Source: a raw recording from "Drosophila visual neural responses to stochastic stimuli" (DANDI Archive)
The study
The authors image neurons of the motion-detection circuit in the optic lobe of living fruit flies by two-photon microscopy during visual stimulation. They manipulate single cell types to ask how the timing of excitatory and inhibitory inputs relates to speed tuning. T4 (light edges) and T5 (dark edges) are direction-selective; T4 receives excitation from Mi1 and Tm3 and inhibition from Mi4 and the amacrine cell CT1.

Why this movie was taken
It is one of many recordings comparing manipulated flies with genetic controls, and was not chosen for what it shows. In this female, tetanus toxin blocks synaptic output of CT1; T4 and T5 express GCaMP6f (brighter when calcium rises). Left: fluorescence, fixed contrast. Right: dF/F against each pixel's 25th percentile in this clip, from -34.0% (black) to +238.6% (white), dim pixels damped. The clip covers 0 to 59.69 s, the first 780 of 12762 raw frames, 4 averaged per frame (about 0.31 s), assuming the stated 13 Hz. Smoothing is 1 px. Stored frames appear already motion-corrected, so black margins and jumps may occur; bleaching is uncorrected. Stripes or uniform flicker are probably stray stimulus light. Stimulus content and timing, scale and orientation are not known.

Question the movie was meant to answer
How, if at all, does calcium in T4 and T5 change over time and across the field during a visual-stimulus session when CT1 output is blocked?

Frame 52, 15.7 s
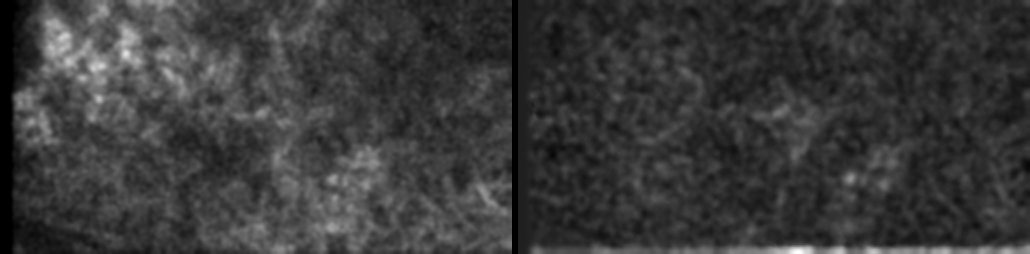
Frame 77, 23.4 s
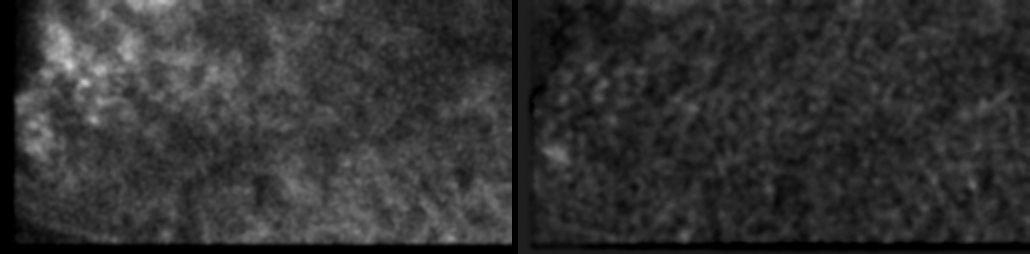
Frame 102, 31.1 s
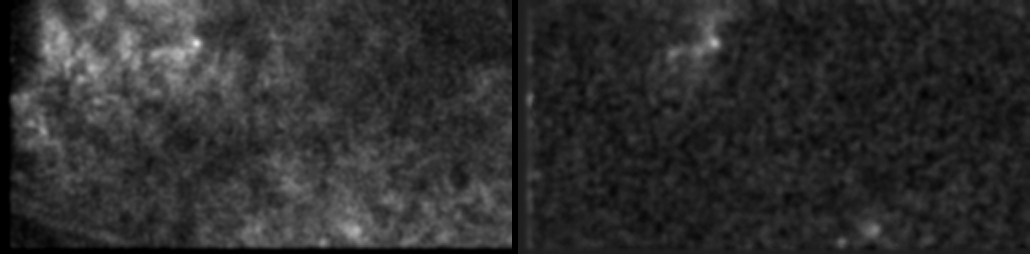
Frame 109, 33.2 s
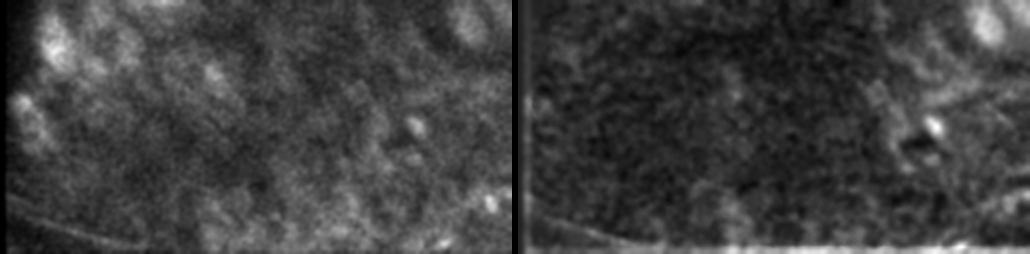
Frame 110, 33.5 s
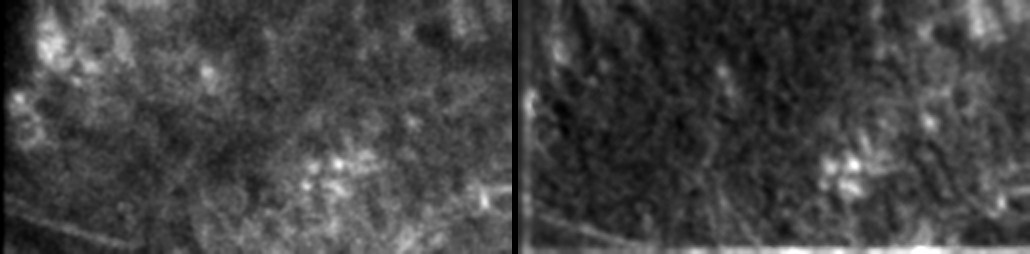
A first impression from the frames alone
One stretch of neuropil gives a weak, long response when activity travels outward and a strong, short one when it travels inward. Frames: the group that appears at 13.5 s, resolves into puncta by 15.1 s and stays faint to about 18 s overlaps closely with the compact group of 33.5 to 35.1 s. The first follows an advance away from the terminal-rich patch; the second is part of an advance toward it and is much brighter and shorter. Known: T4 and T5 subtypes prefer different directions, and T4 and T5 prefer opposite contrast polarity. Inference: the two sweeps may recruit preferred and less preferred cells at one retinotopic site, or one stimulus may be slower. If the same cells are involved, the long weak response is where lost CT1 inhibition could show. The notes treat these events separately.

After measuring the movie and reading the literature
Two calcium bursts come from neighbouring nerve branches
Two bursts of calcium activity that looked like one spot responding weakly and then strongly to opposite sweeps come mostly from different neighbouring nerve branches, each seen once, and this clip does not show why different branches were active.

Two things come first. The stimulus record and repeats that this claim needs are absent, and the control that a direction account needs failed in this movie: sweeps in the same direction do not share pixels (whole-field r 0.04 and -0.12; 0 of 6 sweep pairs correlate at the site).

The claim was that one patch answers an outward sweep weakly and long, and an inward sweep strongly and briefly. Both bursts are real, once each, in one fly: 0.55 dF/F and 2.8 s at 14.2 s, then 2.1 and 1.2 s at 34.2 s, after subtracting the frame median. They are mostly not one patch. Their masks share 38 pixels of 429 and 773; the strongest tenth share 3 where chance gives 41; and the bright group's own pixels barely respond in the first sweep. Registration error is about 1 pixel in frames 111-116, while the centroids differ by about 11 and 5.5 pixels. The negative map correlation is not unusual against moved windows (42% as low), so the groups are distinct rather than shown to be mutually exclusive. The inward movement of the second sweep is measured; the outward movement of the first rests on three regional peak times.

Other movies help only in part. Activity recurs at similar times, and in 3 of 5 fronts reverse at matched speed. In these three, same-direction sweeps share pixels (r 0.17 to 0.69) and opposite ones do not (-0.27 to 0.08); in the Mi4 control they form adjacent bands. In the other 2 of 5, maps follow light level, not direction. Thus direction preference is plausible for the main movie but untested, at about even odds; focus change or sparse single responses would also do.

The CT1 idea has little support. Weak responses at least twice as long as strong ones occur in 14/43 tiles here, the highest of six movies, but in 14/52 and 0/42 in the other CT1-blocked flies, 14/93 and 5/23 in controls, and 7/30 with Mi4 block. Tiles are not independent and flies are few, so this neither shows nor excludes an effect. In the 38 border pixels the weak-long and strong-short pattern does occur, perhaps with blur from the brighter group.

Direction-specific layers of T4/T5 terminals are established; layers cannot be identified here. The source paper could not be read. The reader was right that different cells are involved, and the single-site reading is mostly wrong.

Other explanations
1. Same cells, preferred versus null direction, with the null response prolonged by CT1 block: about 4%. For: 38 border pixels; this movie has the highest pooled fraction of weak-long tiles (14/43) and, for tiles weaker in the second sweep, 7/15. Against: B's core is silent in the first sweep; another CT1-TNT fly gives 0/42; controls reach 22% pooled and 36% (5/14) in one order; fractions vary with tile size (main 26-33%, controls 12-23%). Neighbouring tiles are not independent and each group has few flies, so no CT1 difference can be claimed or excluded.
2. Focus or tissue movement brings other neurites into the plane at 33-34 s: about 10-15%, compatible with 'different neurites'. For: outline change and poor right-side registration in frames 108-110. Against: <=1 px residual later. Not excluded in z.
3. A local warp moves the same neurites by about 12-18 px: about 5%. Against: best shift reaches only r 0.58.
4. Contrast polarity: about 3%. Background is raised after both sweeps (1.04, 1.03 against 0.92-0.97), small here, and could be calcium rather than light. The same sign is inferred.
5. Stimulus speed: about 3%. Fronts are speed-matched in other2, other5, other6; but in other4 the front direction does not follow the pattern (+42 px/s, r 0.70 in the third sweep; first unmeasurable), and main's second light sweep is -38 px/s against -70 to -82 elsewhere, with unknown scale.
6. A is long partly because several neurites and slow background add up: contributor (3.7 to 2.8 s after subtraction).

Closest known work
Nearest opened: PMC5047565 (passages): T4/T5 terminals imaged in the lobula plate respond in specific sublayers to the four cardinal directions. Same: neighbouring T4/T5 branches respond to different sweeps. Differs: controlled gratings, intact flies, GCaMP5, identified layers; none of these holds for the main movie.
PMC5582866 (passages): four directional subtypes of T4 and T5, null-direction suppression, one layer per subtype. Background for the direction account.
PMC8371135 (passages): CT1 as T5 input on the leading side; passages read do not test response length after CT1 block.
PMC13211874 (abstract opening only, not opened): blocking C2/C3 affects direction selectivity; different cells.
Left as new: nothing established. That neighbouring T4/T5 branches respond to different stimuli is known; the weak-long/strong-short border is one untested instance.

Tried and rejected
Overlap at four thresholds and rigid shifts to 25 px; split-side registration; saturation and repeated frames (none repeated). General weak-and-long rule over 8 px tiles: median weak/strong width ratio 1.0 in five movies, 0.8 in one. My first draft's claim that direction explains this site at about 85% was withdrawn after the same-direction control failed in the main movie. My first draft also compared only one order of sweeps, which hid 7/15 in the main movie; the pooled counts are now given. It also called the territories in three other movies 'almost exclusive'; for the opposite light sweeps overlap is only at chance.
Could processing make it? Four-frame averaging (0.31 s) and 1 px smoothing cannot create two groups 11-18 px apart or the 2.8 against 1.2 s widths, but they blur the 38-pixel border. The percentile baseline alters dF/F size. A single optical section hides z movement, and the excerpt (780 of 12762 raw frames) removes repeats.

